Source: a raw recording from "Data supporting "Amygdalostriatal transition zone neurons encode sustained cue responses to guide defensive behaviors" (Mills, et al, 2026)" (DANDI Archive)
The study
The authors record from the amygdalostriatal transition zone (ASt), between the amygdala and the tail of the striatum, in freely moving mice. They ask how its Drd1a- or Drd2-expressing neurons represent threat and reward cues, and how this relates to defensive behaviour. Tasks are Pavlovian discrimination or contextual fear conditioning.

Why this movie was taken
It is one recording of many, not chosen for what it shows. Male Drd1a-Cre mouse K010 (about P60) is in the unconditioned control context (context B) on day 4 of contextual fear conditioning; other files show the fear-conditioned context. A head-mounted one-photon Miniscope images an unnamed calcium indicator in Drd1a neurons, brighter when a cell is active. Left: fluorescence, mostly out-of-focus glow. Right: local change from each pixel's baseline (30th percentile in this clip), smoothed, diffuse background subtracted; active cells are bright spots, and paired light and dark edges are residual motion. The clip is 178 frames, about 0.34 s apart (5 raw frames averaged), 0 to 59.57 s, starting 549 s into the recording. The authors' motion-corrected movie was cropped to the lit lens area and enlarged. Bleaching is not corrected. Contrast is fixed; scale is unknown; orientation may be rotated or mirrored. No stimuli are logged and behaviour is not shown.

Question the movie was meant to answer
Which Drd1a neurons, if any, change their calcium signal in the control context, when, where and for how long?

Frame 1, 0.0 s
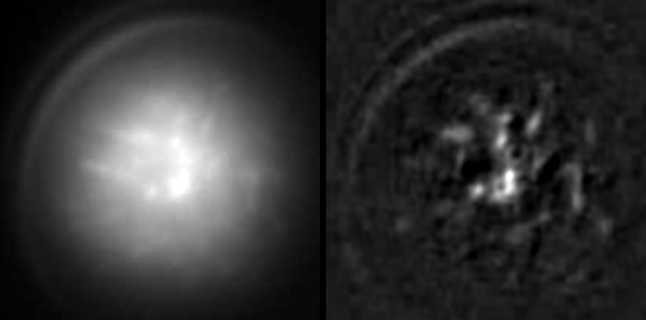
The Drd1a neurons of the ASt are probably mostly striatal-type GABAergic projection neurons. Elsewhere in the striatum, such cells rest at a hyperpolarised potential and are driven to threshold by a fairly small number of powerful inputs (PMC11057506), here probably from cortex, thalamus and amygdala. Dopamine acting on Gs-coupled D1 receptors makes them more responsive to that drive. Firing opens voltage-gated calcium channels, and the indicator brightens quickly, then dims over roughly a second or more as calcium is pumped out and unbinds, so each transient probably reports a burst rather than single spikes. The recording asks which of these cells become active in a context the mouse has not learned to link with shock; with no behaviour shown, activity cannot be tied to movement or freezing.

At the start, a small central group of neurons appears to hold raised calcium: one compact cluster, perhaps two or more touching cells, stands well above its own baseline, with a smaller probable cell beside it and another a short distance away. Most of the field stays near baseline, consistent with sparse striatal firing. The fainter streaks are less certain, because adjoining dark patches and a lit lens rim suggest the tissue is slightly displaced. Whether the bright cells have just fired or are already decaying needs later frames.

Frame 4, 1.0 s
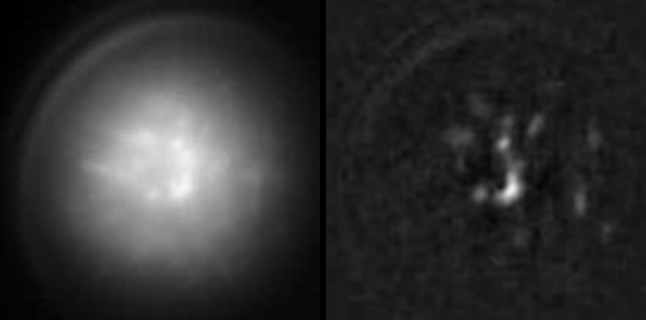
The central Drd1a neurons keep their calcium raised through this second, while some neighbours fall toward baseline. The main cluster stays bright, but its peak passes from one end to the curved body, either because adjoining cells are decaying at different rates or because the tissue has resettled. The small cell beside it loses only about a fifth of its signal, the separate cell nearby about a third, and an elongated one toward the upper right about half. No new cell clearly switches on, so this looks like the tail of earlier firing, with calcium being cleared faster than it enters; slower decline in some cells could mean continued spiking there or simply a larger starting load.

The out-of-focus glow also falls by about 5% within the second. Deeper cells and their processes may be losing calcium too, because in striatal microendoscopy such background carries spatially correlated neuropil activity (PMC11057506). Part of the dimming is probably optical, since the lens rim and dark patches fade along with it as the tissue returns to register. Several fainter patches to either side outlast that shift, so they are more likely than I first suggested to be weakly active cells. The fall in glow looks too fast for ordinary bleaching.

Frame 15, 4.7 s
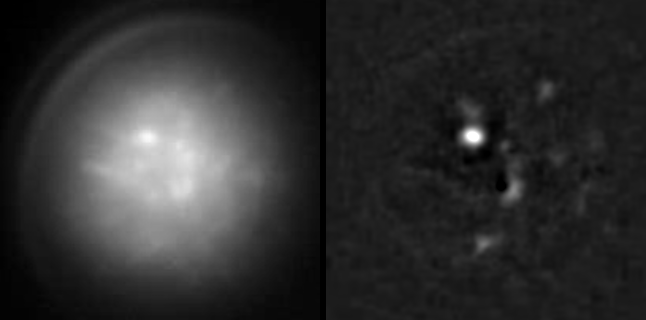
One Drd1a neuron outside the earlier central group fires a strong burst. Its calcium is still at baseline at 3.4 s, reaches about two-thirds of its peak by 3.7 s and tops out at 4.0 to 4.4 s, when the cell stands out even in raw fluorescence; by 4.7 s it has lost about a fifth, so clearance now outpaces entry. A rise within about 0.7 s fits strong excitatory input driving a run of spikes, and its compact, stationary shape argues against motion. The dark surround comes from background subtraction, so it is not evidence of inhibited neighbours.

Two distant patches also brighten weakly from about 4.0 s, and a faint neighbour appears just above the bursting cell by 4.7 s. These may be other cells sharing some of its input, but no broad population joins in.

The central cluster meanwhile fades steadily and its small neighbour is nearly lost. This fade does not follow the small tissue shifts, so it is probably calcium clearance. A dark spot persists against the cluster's curved edge whatever the tissue position; it may be a usually active neighbour below its usual calcium, although uncorrected local displacement could look the same.

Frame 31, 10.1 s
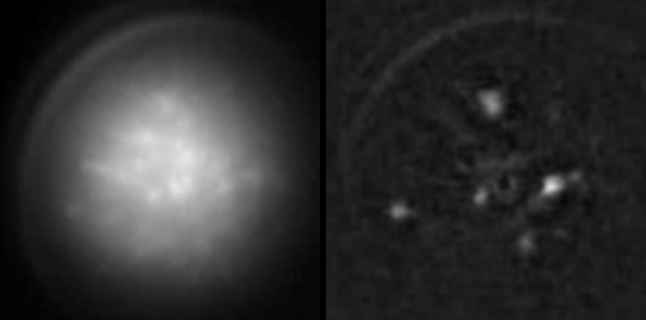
The Drd1a neurons fall almost silent, then several widely separated cells switch on within about two seconds. The cell that burst earlier clears its calcium smoothly, to under half by 5.7 s and nearly gone by 8.4 s, with no sign of renewed strong firing. Its faint upper neighbour and one lower patch peak weakly near 5.0 s and fade with it. One small cell gives a weak transient around 6.4 to 7.4 s. By 9.1 s two cells on opposite sides of the field have risen; by 10.1 s one is brighter still while the other has dimmed slightly, and three more patches have appeared. Rim displacement at 10.1 s makes the faintest uncertain, but the main spots are compact and lack paired dark edges. Their staggered onsets suggest shared excitatory drive reaching scattered cells, though chance overlap is possible.

The central dark spot outlasts its bright flank, keeps its depth as the tissue shifts, and disappears as the central structure brightens again. It may be a usually active cell that paused and resumed, although local tissue shift remains possible.

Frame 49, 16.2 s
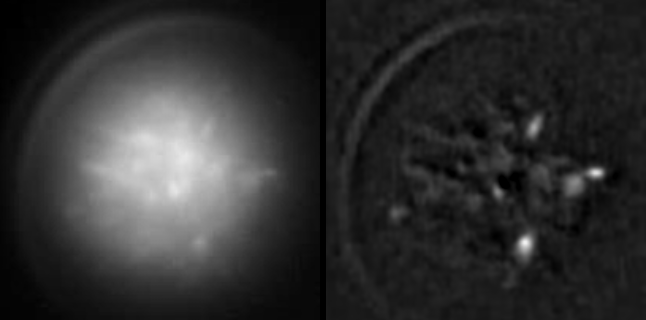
The Drd1a neurons complete one loosely synchronised wave of activity, nearly fall silent, and then three scattered cells switch on together. By 11.1 s the first cells are joined by others, including one near the upper right and a pair near the centre. The left cell, which had lost about half its calcium, fires again and peaks higher near 11.8 s as an elongated neighbour brightens; two more patches rise by 13.1 s, while the upper cells are already fading. By 15.1 s most are close to baseline. Staggered onsets but a common decline strengthen the case for a shared bout of excitatory drive, with calcium cleared as it ends, though this could also follow movement or arousal.

Between 15.5 and 15.8 s the lower cell, a different upper-right cell and a small cell at the far right all begin to rise within one frame, and they are near their peaks by 16.2 s. The lower cell gave a weaker transient near 10.8 s, so it has probably fired again. Near-simultaneous onset in separate places suggests shared input. The tissue shifts at the same moment, adding streaks, dark patches and a brighter rim, but these three spots are compact and do not depend on the shift, so they are probably neurons. The central dark spot now comes partly from displacement.

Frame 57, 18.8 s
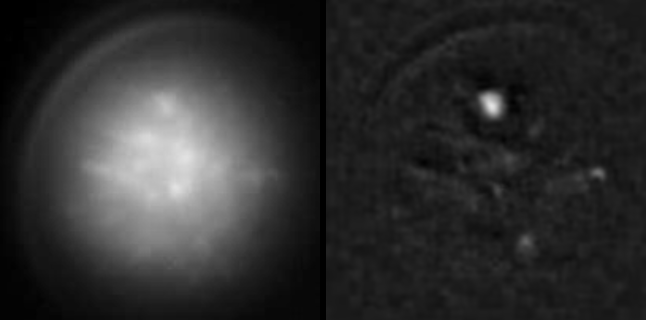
The Drd1a neurons end one brief co-active episode, and then another cell fires strongly on its own. The lower cell, the upper-right cell and two adjoining cells at the right stay raised at 16.5 s, then dim gradually over two seconds or more, as expected when firing stops or slows and calcium is cleared. They outlast the tissue shift, which has largely resolved by 17.2 s, so most of their signal is neuronal. The rounder right-hand cell fades sooner than its small neighbour, whose later arc-like shape may include slight motion. The central dark spot vanishes as the tissue resettles, which supports displacement as its cause this time.

The upper cell, which also took part in the wave near 10 s, is at baseline at 17.8 s, clearly raised at 18.5 s and much brighter at 18.8 s, when it also shows in raw fluorescence. Calcium has entered much faster than it is cleared, probably during a spike burst. Because the others are decaying, its drive looks separate from theirs, though a delayed response to shared input remains possible.

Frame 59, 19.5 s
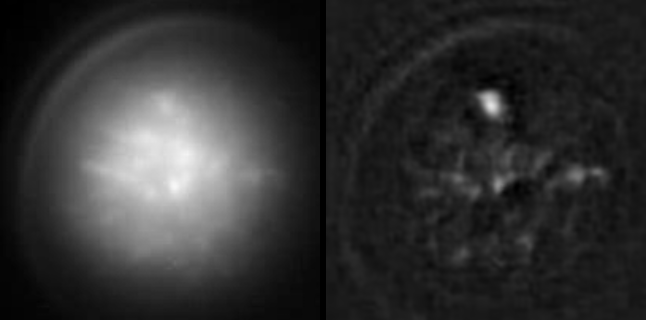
The upper Drd1a neuron passes the top of its transient and begins to clear its calcium. Its rise took only about 0.7 s, peaking at 18.8 s in raw fluorescence; the cell is slightly dimmer at 19.2 s and has lost about a sixth of its signal by 19.5 s. The burst was therefore probably brief, with clearance overtaking entry almost at once. The change signal looks level across these frames only because it averages neighbouring ones. The cell keeps its compact shape and place, so tissue motion does not explain it.

The lower cell continues to lose calcium, as expected once firing has stopped. The rounder right-hand cell, which had faded, is just above its recent low at 19.5 s, possibly the first sign of renewed firing. This is uncertain, because the out-of-focus glow jumps by about 6% at 19.5 s while the tissue shifts: the lens rim brightens, streaks spread through the centre, and the central dark patch returns beside a bright edge. The glow could be many out-of-focus processes gaining calcium together, but the new faint patches in the centre and below are not yet secure evidence of a population response.

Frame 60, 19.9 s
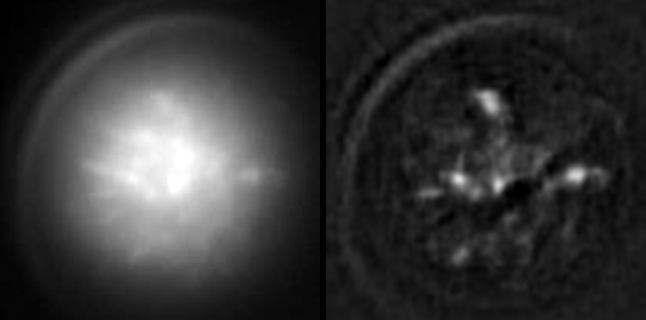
Several scattered Drd1a neurons gain calcium abruptly and together, while the upper cell goes on clearing. Within one frame the rounder right-hand cell and a compact spot left of centre brighten sharply, and an elongated cell farther left rises more weakly; the first two also stand out in raw fluorescence. Such near-simultaneous onsets in separate places fit a shared volley of excitatory input. The upper cell's core shrinks and dims even though the glow around it rises, and the right-hand cell's small neighbour continues the slow decline it began earlier, so not every cell is recruited.

The broad central glow has risen by about 14% in two frames. Displacement moves light within the field but adds almost none to its total, so the tissue shift seen in the streaks, lens rim and deepened central dark patch cannot account for most of this rise. Synchronous calcium entry into out-of-focus cells and their dendrites would; striatal background signals elsewhere are strongly correlated in space (PMC11057506). However, the glow rises by a similar fraction out to the lens edge, so scattered neuronal light cannot be told from a brief change in illumination or optics. Signals that persist after the tissue resettles would be better evidence of shared activity.

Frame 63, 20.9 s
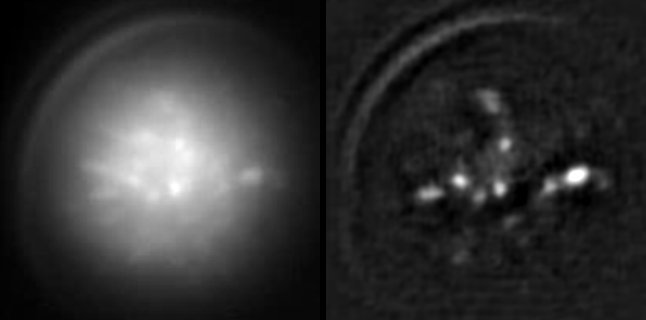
Several scattered Drd1a neurons are now active together, most strongly the right-hand cell. Its calcium keeps climbing to about 20.5 s and then holds, making it the clearest cell in raw fluorescence and confirming renewed firing. The elongated left cell peaks near 20.5 s, and a small round cell between the upper cell and the centre emerges at 20.2 s and holds. The spot left of centre peaks near 20.2 s and then eases, staying compact while the streaks around it fade, as a neuron would. The patch beside the right-hand cell climbs over the same second at a site that also fired in the wave near 10 s, so it is probably a neuron too.

The upper cell and the lower cell keep clearing calcium, so the active set is changing rather than every cell rising. Near-simultaneous onsets with different later courses again fit shared excitatory drive reaching selected cells. The broad central glow loses about 60% of its rise within a second, a fall about as fast as calcium clearance in single cells, which favours a neuronal contribution without proving it. The lens rim stays bright and the central dark patch persists, so tissue displacement continues and the central spot remains uncertain.

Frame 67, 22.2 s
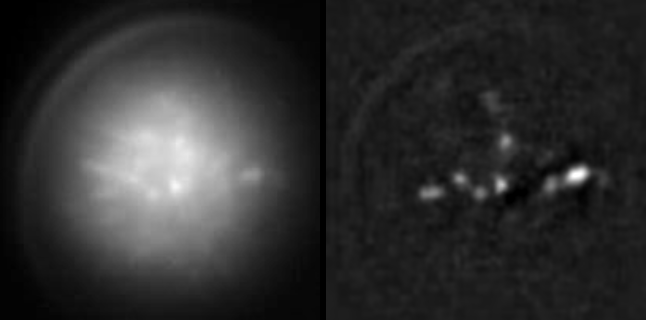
The Drd1a neurons pass from recruitment into a gradual decline, with cells clearing their calcium at different rates. The right-hand cell stays brightest and distinct in raw fluorescence, yet loses almost a quarter of its signal between 20.9 and 22.2 s, and the elongated left cell falls by a similar fraction. The upper cell had lost nearly half over a comparable time after its own peak, so the right-hand cell may still be spiking enough to slow its decline. The spot left of centre falls faster, by more than a third, the upper cell nears baseline and the lower cell is lost, as expected once firing slows or stops. The small round cell holds about level. No new cell clearly switches on.

The lens rim fades almost completely and the glow returns to its usual level while these compact signals remain, so most are neuronal rather than displaced tissue. The patch beside the right-hand cell persists and declines in step with its neighbours, as a cell would. The central spot is less secure: its dark neighbour persists, so some local displacement may remain even with the rim nearly resettled, or that neighbour may be less active than usual.

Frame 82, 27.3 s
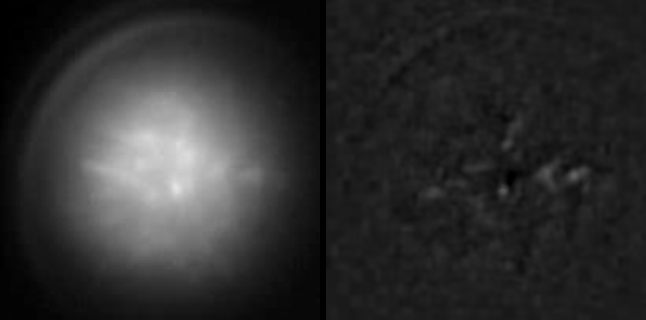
The Drd1a neurons wind down this co-active phase gradually, while a few others fire brief, staggered bursts. The right-hand cell is at about two-thirds of its peak by 22.9 s and falls to about a fifth by 27.3 s, with a short halt near 25 s that may be light from an adjoining neuron; the elongated left cell declines similarly. Such slow falls suggest firing tapered off rather than stopped at once. Two compact cells in the lower field rise in turn, one at 22.9 s and the other by 23.2 s, and an upper patch follows at 23.6 s; all are weak by 24.9 s.

A neuron between the centre and the right-hand cell then switches on by 24.9 s and peaks near 25.2 s, visible in raw fluorescence too, before clearing its calcium. A patch rose at the same place near 12.8 s, so this is probably its second burst. It rises while its neighbours fall, so it probably received separate or delayed excitatory drive. A diffuse patch below the centre may be an out-of-focus cell.

By 27.3 s the population is close to baseline, but streaks and a displaced central dark patch show tissue shift, which may exaggerate the final drop.

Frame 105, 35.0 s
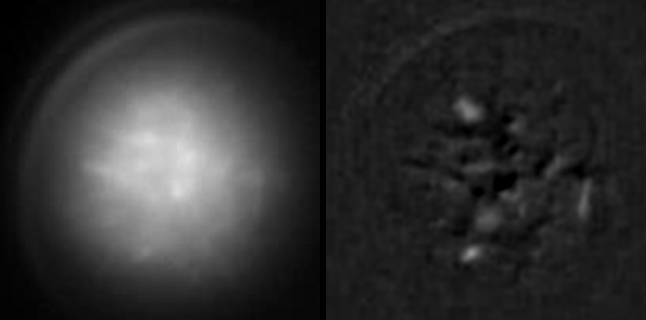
Individual Drd1a neurons now fire in turn, without a broad co-active episode. An upper-left cell, at the site of the weak upper patch near 23.6 s, has a modest transient peaking near 28.3 s, is nearly back to baseline by 30.0 s, and is active again at 35.0 s in the same place and shape, so it probably fired separate bouts. Between them, a lower cell begins to rise by 31.0 s and peaks near 31.6 s, visible in raw fluorescence too. It then loses calcium over more than three seconds, a tail consistent with clearance, perhaps with some continued spiking. The right-hand cell finishes its decay by about 31 s.

The diffuse patch below the centre returns weakly at 32.3 s and more strongly at 35.0 s, possibly an out-of-focus cell. A thin right-hand streak rises from 32.0 to 33.0 s and then fades slowly. That time course does not follow the tissue shift, so it is more likely a process or a cell seen edge-on than pure motion, although its thin shape leaves this open. The central light-dark pair reverses its orientation as the tissue shifts after 31 s, which points to displacement of a steadily bright structure here.

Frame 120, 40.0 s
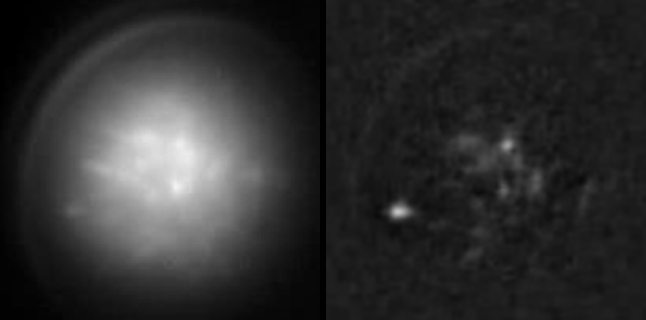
The Drd1a neurons keep passing activity from cell to cell, then a peripheral left-hand cell fires strongly. The upper-left cell stays high to 35.7 s and loses its calcium within about two seconds, while the lower cell's decay lasts until about 38 s. That tail of over six seconds makes some continued spiking likelier. The diffuse patch below the centre strengthens as the streaks around it fade, supporting an out-of-focus cell.

An elongated cell right of centre switches on by 36.7 s, stays active to 38.4 s, then declines. A weak patch near the left edge appears at 37.7 s; the cell that is faint at 39.0 s and intense by 39.7 s, also in raw fluorescence, lies slightly to one side, so these may be two neighbours. The intense cell occupies the site that fired twice in the wave near 9 to 12 s, so one neuron has probably been recruited again after a silence of over 20 s. A small round cell above the centre rises too, perhaps sharing excitatory drive.

The central dark spot vanishes as the raw structure sharpens, so the faint patches there may be tissue or focus shift.

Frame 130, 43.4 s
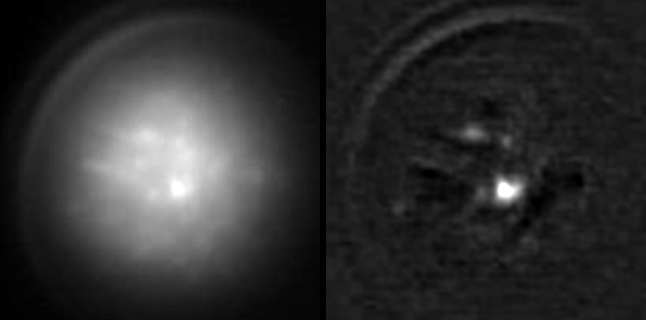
Two Drd1a neurons fire strongly in succession as the left-hand cell clears its calcium over about three seconds. A cell above and left of the centre, at most faintly raised at 40.4 s, is intense by 40.7 s and distinct in raw fluorescence. It tops out at 41.1 s, then decays steadily to about a quarter of its peak by 43.4 s, consistent with one short spike burst followed by clearance. It occupies the same place as the cell that burst at 4.0 s and repeats its fast rise and smooth decay, so probably one neuron has fired twice, more than half a minute apart. The small round cell above the centre fades more slowly.

The central structure brightens more gradually, from a small spot at 40.7 s to the strongest signal by 43.4 s, while its neighbour is decaying. This slower climb suggests continued spiking that keeps adding calcium. The tissue shifts late in the interval, as the brighter rim and dark patches show, but the signal is about as strong when that shift is allowed for, and the raw spot itself brightens. This structure therefore probably includes a neuron that can fire, as well as producing light-dark pairs when it moves. The faint patch beside it fades after 41.1 s and remains uncertain.

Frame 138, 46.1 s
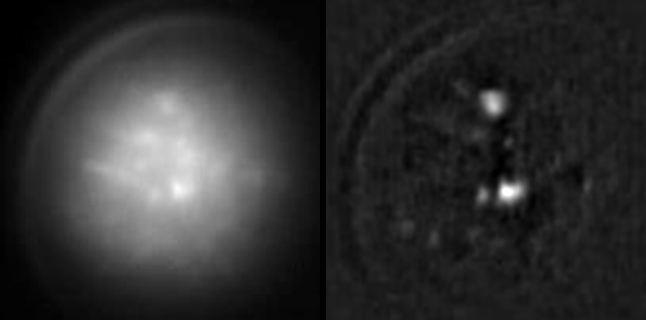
The central Drd1a neuron holds its calcium high for the whole interval, now with a second cell beside it firing a shorter burst. That neighbour rises through 43.8 s, peaks near 44.4 s when it is also distinct in raw fluorescence, and has lost much of its calcium by 46.1 s. I was too cautious about this patch: it follows its own time course and stays in place as the rim fades, so it is probably a neuron, perhaps sharing some of the central cell's input. The central cell shrinks only slightly, which suggests continued spiking, although its core is at the display limit and could hide some decay.

The cell above and left of the centre finishes clearing. An upper cell, at baseline at 45.1 s, is raised by 45.8 s and bright by 46.1 s, in raw fluorescence too, so calcium entry still exceeds clearance. Two lower-left patches brighten weakly at 45.8 s and are already fading, so shared drive to them is only a possibility.

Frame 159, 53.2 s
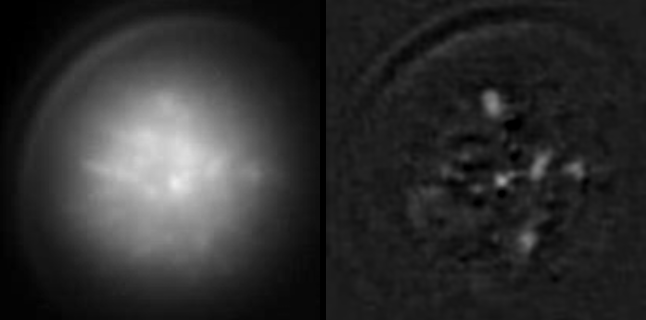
The upper Drd1a neuron fires twice in this period, while the central neuron slowly winds down. After the burst that was rising at 46.1 s, the upper cell's calcium falls almost to baseline by 50.5 s, then climbs again to a strong peak near 51.5 s, visible in raw fluorescence too, before dimming by 53.2 s. The same place and shape return, and match this cell's bursts near 10 and 19 s, so separate bouts of excitatory drive probably reached one cell. Its left-hand neighbour rises weakly with the second burst. The central cell declines over more than five seconds, long enough to suggest that spiking tapered off rather than stopped at once.

Activity also passes through a left-of-centre group: one cell rises at 47.1 s and peaks near 47.8 s, and as it fades an elongated neighbour has become active by 49.5 s. Both sites were active together near 20 s but now fire in turn, so they need not share every input.

The lower cell that fired at 16 s appears again at 51.8 s, peaks near 52.2 s and has lost about half its calcium by 53.2 s, when two right-hand patches brighten. These patches are probably partly neuronal, but tissue shift now distorts the rim and places a dark spot below the central one, so their size and the central cell's state are uncertain.

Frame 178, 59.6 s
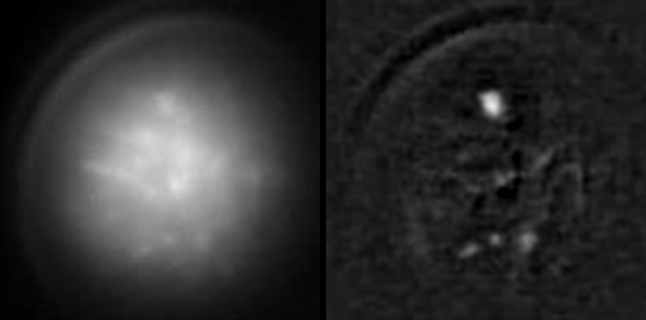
The Drd1a neurons of the lower field fire in sequence while two adjacent upper cells take turns. By 55.2 s a lower-left cell is intense, in raw fluorescence too, and its calcium then declines for over four seconds, probably clearance prolonged by some continued spiking. It is at the site that fired near 31.6 s and repeats that slow tail. A small neighbour appears by 57.6 s, peaks near 58 s and is fading at 59.6 s, when the lower cell that had dimmed after 53.2 s returns. Staggered local input could produce this order, though the cells may be independent.

The upper cell fades by 54.2 s and its left-hand neighbour, the upper-left cell active near 28 and 35 s, peaks near 55.2 s. The upper cell brightens again from 58.6 s, strongly by 58.9 s, in the same place as its earlier transients. The two positions stay distinct throughout, so two neighbouring neurons, each firing repeatedly, are likelier than one cell that shifts.

By 57.6 s, with the tissue back in register, the central cell is near baseline. The clip ends with sparse, shifting activity drawn largely from cells that had fired before; without behaviour or the conditioned context, it cannot be assigned to safety coding.

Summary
Drd1a neurons of the ASt are probably mostly striatal-type projection neurons. Elsewhere in the striatum, such cells rest hyperpolarised until strong excitatory input drives spikes (PMC11057506); calcium then enters and is cleared over seconds. Here a few cells were active at a time, and the active set kept changing but was drawn repeatedly from the same sites. Central signals were already decaying at 0 s, and one neuron burst at 4.0 s. Scattered cells formed a staggered co-active wave from about 9 to 15 s, three cells rose together near 15.8 s, and others rose together at 19.9 s, with a broad rise in glow, to start a longer episode lasting to about 25 s and led by the right-hand cell. Activity then mostly passed from cell to cell: a lower-left cell (31 to 38 s), the left-hand cell (39.7 s), the cell that had burst at 4.0 s (again at 40.7 s), the central cell (40 to about 52 s), the upper cell (46, 51.5 and 59 s, after earlier bursts near 10 and 19 s) and lower-field cells (52 to 59.6 s). Shared drive would explain the co-active episodes, but the inputs were not recorded.

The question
Mostly answered for this clip. At least a dozen scattered Drd1a sites change their calcium in the control context, most of them more than once. Clear examples are the cell above and left of centre (4.0 and 40.7 s), the lower cell (16.2 s), right-hand cell (20.9 s), left-hand cell (11.8 and 39.7 s), lower-left cell (31.6 and 55.2 s) and upper cell (five bursts): each is compact and also visible in raw fluorescence. Typical transients rise within about 0.7 s, halve in 1 to 2 s and last about 2 to 5 s; the right-hand and central cells stay raised for roughly 8 to 12 s, which is not the same as firing that long. The central signal at 0 s survives allowance for tissue shift, but the dark spots and streaks around the centre at 16 to 21 s are partly displacement, and steadily active cells may be hidden in the baseline. Without behaviour or the conditioned context in this movie, it cannot show context selectivity or a link to defence.

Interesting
First, co-activity is commoner before about 27 s than after: on average about four of 18 measured sites are raised at once early, and two later, and activity clumps more than when each cell's trace is shifted in time at random. The bout at 19.9 s comes with a 14% rise in glow that fades like calcium. This could reflect shared input, arousal or movement. Confidence is moderate for the clumping and low for its cause, since one minute was tested, spill-over from glow can inflate correlations, and an optical change could add to the glow. Demixed traces aligned to head acceleration, freezing and the excitation-light level would test it.

Second, the right-hand and central cells outlast most others, taking about three seconds to halve. They may receive sustained drive or stay excitable longer, perhaps through D1 signalling. Long signals are moderately certain; the mechanism is a guess, and clipping or focus could contribute for the central cell. Electrophysiology with D1 blockade, and deconvolved traces, could separate continued spiking from slow clearance.

Third, most sites fire repeatedly, often after tens of seconds of silence and with different partners, and two adjacent upper cells mostly take turns. Reuse could indicate stable input to particular cells, combined afresh in each bout; alternation could involve lateral inhibition. Reuse of sites is fairly sure, single-cell identity less so, and inhibition speculative. Cellular-resolution two-photon imaging, tracking across sessions and paired slice recordings would test these.

